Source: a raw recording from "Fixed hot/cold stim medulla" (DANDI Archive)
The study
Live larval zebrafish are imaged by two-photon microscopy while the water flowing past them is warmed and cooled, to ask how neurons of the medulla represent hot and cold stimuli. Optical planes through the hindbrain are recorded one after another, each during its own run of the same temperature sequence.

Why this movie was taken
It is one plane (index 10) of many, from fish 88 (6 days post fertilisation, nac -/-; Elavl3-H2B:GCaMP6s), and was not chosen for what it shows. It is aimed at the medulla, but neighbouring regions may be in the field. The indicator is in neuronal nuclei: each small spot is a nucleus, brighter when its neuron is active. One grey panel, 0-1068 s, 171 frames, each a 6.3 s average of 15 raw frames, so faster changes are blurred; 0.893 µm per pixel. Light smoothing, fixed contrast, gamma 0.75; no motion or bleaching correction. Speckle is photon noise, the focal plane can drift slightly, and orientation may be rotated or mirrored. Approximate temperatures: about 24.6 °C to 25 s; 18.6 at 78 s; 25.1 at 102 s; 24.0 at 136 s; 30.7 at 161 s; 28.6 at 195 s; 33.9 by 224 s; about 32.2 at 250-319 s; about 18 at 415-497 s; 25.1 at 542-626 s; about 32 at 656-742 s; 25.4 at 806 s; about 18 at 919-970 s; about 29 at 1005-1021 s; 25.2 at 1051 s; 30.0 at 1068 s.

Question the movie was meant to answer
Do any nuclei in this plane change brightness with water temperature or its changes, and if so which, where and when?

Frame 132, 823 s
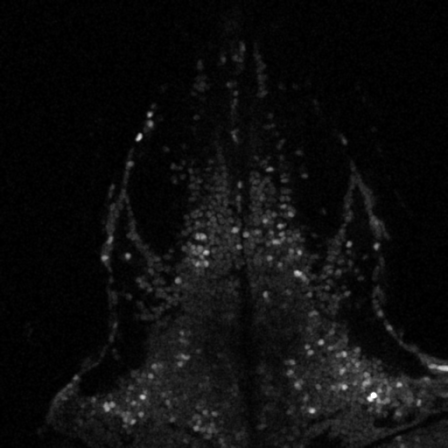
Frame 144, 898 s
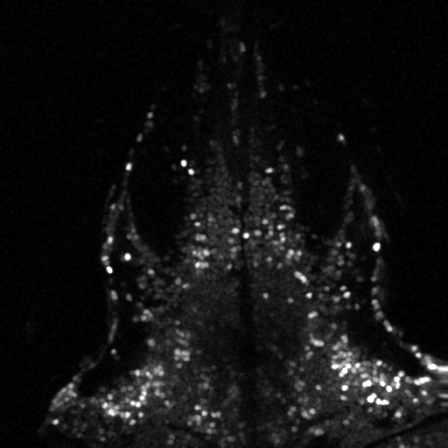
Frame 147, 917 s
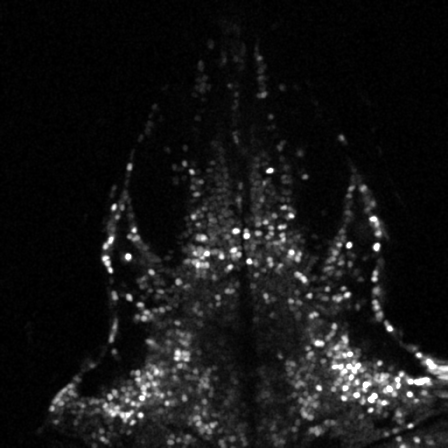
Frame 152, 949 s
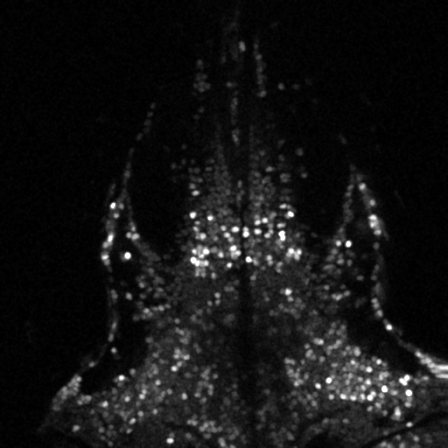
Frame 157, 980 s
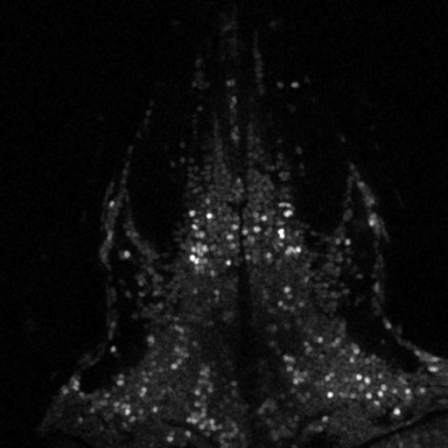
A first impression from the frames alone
An isolated, roughly mirrored pair of cells stays active through steady cold, separate from the adapting hindbrain groups. Seen: on the side opposite the stronger lateral cluster, one isolated nucleus is visible by 880 s, bright at 898-974 s through the 18 °C plateau, and weaker at 980 s as rewarming starts. A nucleus at a matching place is bright at 57-63 s and 440-515 s. A rough counterpart on the other side is bright at 396-452 s and 911-974 s. Both stay bright while most lateral rostral neurons fade at 942-980 s, and the cell stays bright at 484-490 s although neighbouring tissue has drifted. Inference: these may be sustained cold-sensing cells, possibly in a cranial ganglion. The notes grouped them with peripheral cells of unknown identity. If so, the split between phasic and tonic cold signals could already exist in the input, and hindbrain adaptation would not be its only source.

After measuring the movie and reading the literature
Isolated cold-active cells seen through drifting focus
Two isolated cells on opposite sides of a young zebrafish's hindbrain light up in cold water, but the picture slid through the tissue, so steady activity could be shown for only one of the two, and nothing shows that they lie in a sensory ganglion.

What speaks against the finding comes first. At a matched focal plane, steady activity is shown for 1 of the 2 cells, in one of two long cold periods. The right cell is covered for only 26-38 s and then fades as the plane moves. The second cold period has no matched frames. Identity, ganglion origin and any effect on the mid-hindbrain are untested.

Both isolated nuclei are real and cold-driven: 2 of 2 brighten in 3 of 3 cold periods and are dark at 32 °C.

Their timing is not clean. During cold the plane slides through the tissue: structure at 477 s correlates with that at 414 s at only 0.53-0.71, against 0.96-0.97 for adjacent frames. On the plateaus the left cell follows the plane coordinate at r = -0.93 and -0.86, the right at +0.88 and +0.81. The left cell's appearance at 439-445 s on steady 18 °C water, and the right cell's fading soon after, are best read as one nucleus entering focus while the other leaves. This coordinate also trends with time, so some neural change cannot be excluded.

In the third cold period the plane goes out and returns. With frames matched directly, left late/early ratios are 0.99-1.20 over up to 44 s; right ratios are 1.01-1.18 over up to 38 s, then 0.61 by 973 s at poor match. The earliest frames precede full cold, which favours ratios near one. The left cell is clipped at the display ceiling; its unclipped edge does not fade. It falls on rewarming with the plane unchanged.

Nor are the cells set apart. Lateral rostral nuclei fall to a median 0.58, but 36% of them hold at 0.8 or more, and mid-hindbrain nuclei rise to 1.41. Half of the pocket nuclei in this movie (5 of 10) hold at the best-matched pair.

A cranial ganglion is unlikely, not excluded. Adjacent planes and two other fish show paired dark pockets bordered by nuclei continuous with the brain. With an indicator confined to nuclei, neuropil would look black. This is inference.

Pockets with cold-on isolated nuclei recur in 5 of 5 other movies. Holding in both long cold periods occurs in 3 nuclei, all fish 88, none in fish 89 or 95, with the second period unmatched.

Could processing have made it? Averaging over 6.3 s cannot create persistence over tens of seconds, but hides fast adaptation; slow nuclear indicator, fixed contrast clipping and absent axial correction all bias towards apparent plateaus or false onsets.

In mouse skin, sustained and declining cold afferents are known (PMC5392520), so a split already in the input would be ordinary. What is left is one weakly adapting cold cell in a zebrafish lateral pocket.

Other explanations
1. Drift makes or hides the apparent persistence, especially for R (about 17%). For: |r| 0.81-0.93 with plane coordinate; L rises at 433-445 s on steady 18 °C; R falls to 0.61 by 973 s as the plane moves. Against, for L only: matched ratios 0.99-1.20, and rewarming fall with z unchanged. Drift does not explain the cold dependence: three separate cold periods.
2. First-order thermoreceptors in a cranial ganglion (about 8%). For: isolated, lateral, cold-on. Against: pocket enclosed by nuclei continuous with brain in adjacent planes and other fish. Not excluded without a label.
3. Real adaptation hidden by saturation, mainly L (about 6%). For: up to 26 clipped pixels. Against: the unclipped ring does not fall, though focus affects it.
4. Non-neuronal cells or direct temperature effect on fluorescence (about 4%). Against: neighbours in the same pocket adapt or stay dim. No calcium-insensitive reference exists, so untested.

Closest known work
Nearest opened: PMC5392520 (passages), mouse cutaneous afferents; cold C-fibres respond 'with sustained responses throughout the duration of stimulation', while CMC-HTMR afferents reduce responsiveness in the cold range. Same: sustained and declining cold responses, already among primary afferents. Differs: mouse, electrophysiology, identified afferents. What is left as new: only that one isolated nucleus in the lateral hindbrain of one zebrafish, in a nucleus-poor pocket, shows no decay over about 44 s of cold. Also opened: PMC4244806 (passages), nuclear GCaMP in zebrafish, no temperature; PMC8320254 (no match for adapt/tonic/sustained), mouse cold-sensing ganglion neurons. Abstract opening only: PMC3977991, TRPM8 axons in trigeminal sensory nuclei and dorsal horn. No open paper found on sustained cold cells of the zebrafish lateral hindbrain; search covered titles and abstracts only.

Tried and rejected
Raw traces at face value: rejected after plane analysis. My first statement that both cells persist: narrowed to L after direct frame matching. L's onset at 439-445 s as delayed recruitment: rejected; at 904 s it is already full. One homologous pair: not supported. Late/early in the second cold period, in any movie, as proof of adaptation or its absence: rejected, since no matched pair exists (NCC 0.59-0.85). Background brightness as proof of tissue: inconclusive. Not possible here: atlas registration, ganglion label, reference channel, axial correction from a stack, longer cold steps. One search refused for quota.

